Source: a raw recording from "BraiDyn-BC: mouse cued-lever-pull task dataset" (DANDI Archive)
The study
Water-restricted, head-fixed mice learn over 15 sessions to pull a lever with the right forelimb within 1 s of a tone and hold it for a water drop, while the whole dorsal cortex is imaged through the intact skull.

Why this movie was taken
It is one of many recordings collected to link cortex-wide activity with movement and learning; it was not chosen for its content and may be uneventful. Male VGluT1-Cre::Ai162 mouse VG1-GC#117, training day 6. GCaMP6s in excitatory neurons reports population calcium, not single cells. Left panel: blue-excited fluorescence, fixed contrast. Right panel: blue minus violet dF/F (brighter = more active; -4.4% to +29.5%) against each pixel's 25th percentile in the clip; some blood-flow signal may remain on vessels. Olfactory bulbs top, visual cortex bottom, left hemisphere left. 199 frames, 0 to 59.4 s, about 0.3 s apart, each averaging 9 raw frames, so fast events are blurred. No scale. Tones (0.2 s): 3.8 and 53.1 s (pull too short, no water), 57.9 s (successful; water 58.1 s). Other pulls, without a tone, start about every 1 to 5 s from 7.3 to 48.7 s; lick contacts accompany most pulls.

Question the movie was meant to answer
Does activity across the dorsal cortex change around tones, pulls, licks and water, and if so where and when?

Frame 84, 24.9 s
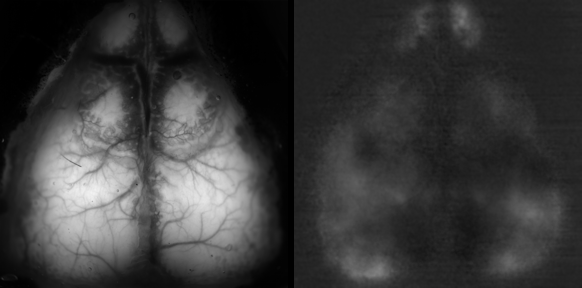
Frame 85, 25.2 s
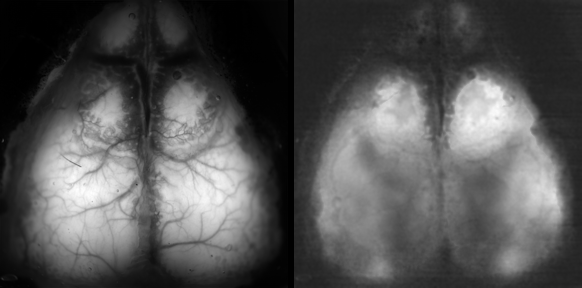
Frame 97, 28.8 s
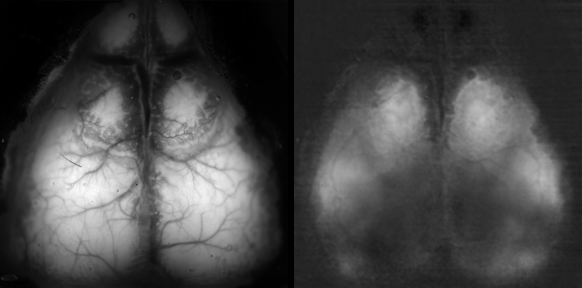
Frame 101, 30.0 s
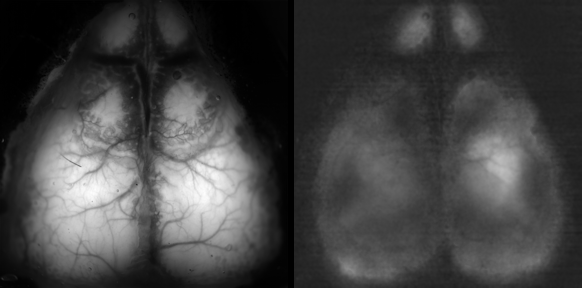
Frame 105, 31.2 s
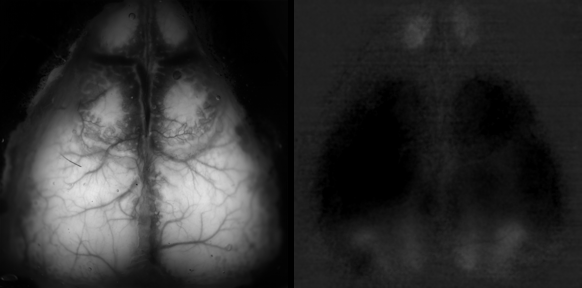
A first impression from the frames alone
Two kinds of quiet state: midline cortex silent in some troughs, relatively active in others. Seen: in the troughs at 6.9, 9.9 and 21.9 s the strips beside the posterior midline are among the darkest tissue. At 18.6, 40.5 and 52.5 s the same strips, with medial frontal patches, stand above dark limb and lateral cortex in an hourglass pattern. From the logged pulls, the first group falls about 2.3 to 2.7 s after the previous pull and the second about 2.9 to 3.8 s after, in longer pauses. Retrosplenial patches also appear at 57.0 s, late in another long pause and just before the posterolateral burst. Inference: quiet is not one state; a midline network opposed to sensorimotor cortex may emerge as a pause lengthens, as default-mode-like networks do in other work. Slower blood-volume recovery near the sinus is a real alternative, and the pause ending at 15.0 s does not show the pattern clearly.

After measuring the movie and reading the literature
Midline cortex brightness varies between lever pulls
When limb cortex falls quiet, the strips beside the rear midline are sometimes dimmer and sometimes briefly brighter than it, in 6 of 6 one-minute clips from three mice, but these look like a continuous range rather than two resting states and do not depend on time since the last pull.

The frames are as described, but the states are not. With limb cortex at its floor, tissue beside the posterior midline, retrosplenial by position, is dark at 6.9, 9.9 and 21.9 s and raised at 18.6, 40.5 and 52.5 s, a swing of about 5 points relative to limb cortex. Blue fluorescence alone keeps two thirds of that swing, so the violet subtraction exaggerates it without creating it. Blue still holds some blood signal, so a neuronal origin is likely but not proved.

Three tests went against larger readings. First, two kinds of quiet: one Gaussian is preferred over two in 6 of 6 movies, in corrected and blue data; clustering of whole maps in this clip gives nothing at two or three groups and a marginal excess at four and five. Second, a network that emerges as a pause lengthens: retrosplenial minus limb does not rise with time since the pull beyond chance in any of 4 task movies. Retrosplenial signal alone leans upwards in all four, significantly in one, and longer pauses have higher retrosplenial values in this clip, but position in the clip predicts those values better. Third, a midline network opposed to sensorimotor cortex, as maps with the global signal removed suggested: without that removal the midline is positively correlated with nearly all cortex in 6 of 6 movies, and other region pairs separate just as much in quiet frames.

What is kept is modest. Quiet frames hold both midline-high and midline-low episodes in 6 of 6 clips from three mice, including rest and a clip without pulls, mostly lasting 0.3 to 1.8 s. Such episodes are expected from any continuous signal that is not fully shared across cortex. The best account is ordinary ongoing variation between regions, uncovered when the shared, movement-linked signal drops.

One thing resists this. In this mouse, pauses differ from one another beyond a shift null in 2 of 2 task clips, and not in the 2 of another mouse. Arousal or engagement could do this; the source paper notes retrosplenial activity following pupil dilation, but there is no pupil trace here, so the cause is untested. Medial frontal cortex separately climbs through the pause in this mouse's two clips (rho 0.55 and 0.44), consistent with preparation or with limb signal decay.

Frames average 0.3 s and zero is set within each minute, so timing is blurred and darkness is relative. The nearest paper opened, PMC10592480, already shows non-uniform, arousal-linked rest. Only the description of these short troughs is added.

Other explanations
(1) Midline network emerging as a pause lengthens. Seen for: whole-pause RSC maximum rises with pause length (rho 0.65, 12 pauses); RSC at fixed 1.8-2.8 s too (0.60) and in the last second (0.64); RSC alone against time since pull is positive in 4 of 4 task movies (0.24-0.38), CI excluding zero in 1 of 4; RSC minus limb within pauses r 0.72 and 0.44 in the other mouse; second half of this clip rho 0.37, p 0.06. Against: maxima grow with frames sampled; fixed-window RSC minus limb goes the other way (-0.55); clip position is the stronger correlate of RSC (0.82); RSC minus limb CI includes zero in 4 of 4; within this mouse r 0.18 and -0.03. About 10%.
(2) Blood volume or over-subtraction. Violet RSC minus limb falls with time since pull (rho -0.50), correlates with the corrected difference at -0.57 here and negatively in 6 of 6 movies, partly because violet was rebuilt from the same data. Against: blue alone keeps two thirds of the contrast in the named frames and correlates 0.89-0.95 with the corrected difference in 6 of 6. Blue still contains haemodynamics. Sole cause about 10%; contributor likely.
(3) Arousal, engagement or unlogged face/body movement. Would fit the slow level in this mouse. Load sensor bins of 2 s are too coarse; untested. About 15% as main cause, likely a contributor.
(4) Medial frontal preparation for the next pull, for the frontal half only. Medial frontal minus limb rises with time since pull in 2 of 4 task movies with CI above zero (rho 0.55, 0.44, both this mouse); 0.12 and 0.15 in the other; within-pause r 0.52-0.70 in 4 of 4. Falling limb signal after a pull could give the same.

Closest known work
Nearest opened: PMC10592480 (passages). Awake mouse wide-field neural imaging; rest has initial and sustained correlation states that alternate and differ in pupil size. Same: quiet is not uniform. Differs: 10 s correlation windows, 40 s after locomotion, main change in anterior lateral frontal cortex. Left as new here: only a description of RSC brightness in 1-2 s troughs between self-paced pulls, six clips, no mechanism.
PMC9671502 (passages): wide-field imaging before self-initiated lever pulls with RSC, limb and motor components and 0.1-0.5 Hz fluctuations; passages read do not contrast midline-high and midline-low troughs.
PMC9876570 (passages): agranular RSC deactivation around awake ripples (voltage); no ripple data here.
PMC11116703 (passages): ICA retrosplenial components, strongest in anaesthesia.
PMC6510533 (abstract only): bilateral ongoing fluctuations strongest near the midline. PMC3220684 (abstract only): default-mode-like connectivity in awake rodents.

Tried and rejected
Discrete states: Gaussian mixtures rejected in 6 of 6 movies (in other5 three components tie with one, 279.3 v 279.1); k-means two and three clusters inside the null, four and five marginally outside. Opposed midline network: rejected without global regression, 6 of 6. RSC-specific decoupling: rejected, other pairs decouple as much. Pause length: sampling-biased maxima, fixed windows disagree in sign. Regression correction in other movies: unstable, even negative violet slopes (-2.65 to 1.66), so its results there (rho -0.63 in day 14, +0.32 in other5) are not trusted. Named-frame similarity: hourglass frames correlate 0.57, 0.67 and only 0.30; 18.6 s is most like the 31.2 s frame (0.70), so the group is loose.
Processing that could shape the result: each frame averages 0.3 s and GCaMP6s is slow, so durations are upper-smoothed and short events blurred; the 60 s excerpt sets the 25th-percentile zero for each pixel, so absolute dark or bright is relative to this clip (I used median-centred counts); 8-bit display clips at -4.4%, touching only the darkest pixels; blue minus violet exaggerates the contrast by about a third. None of these would create differences between frames of the same pixel in blue alone.

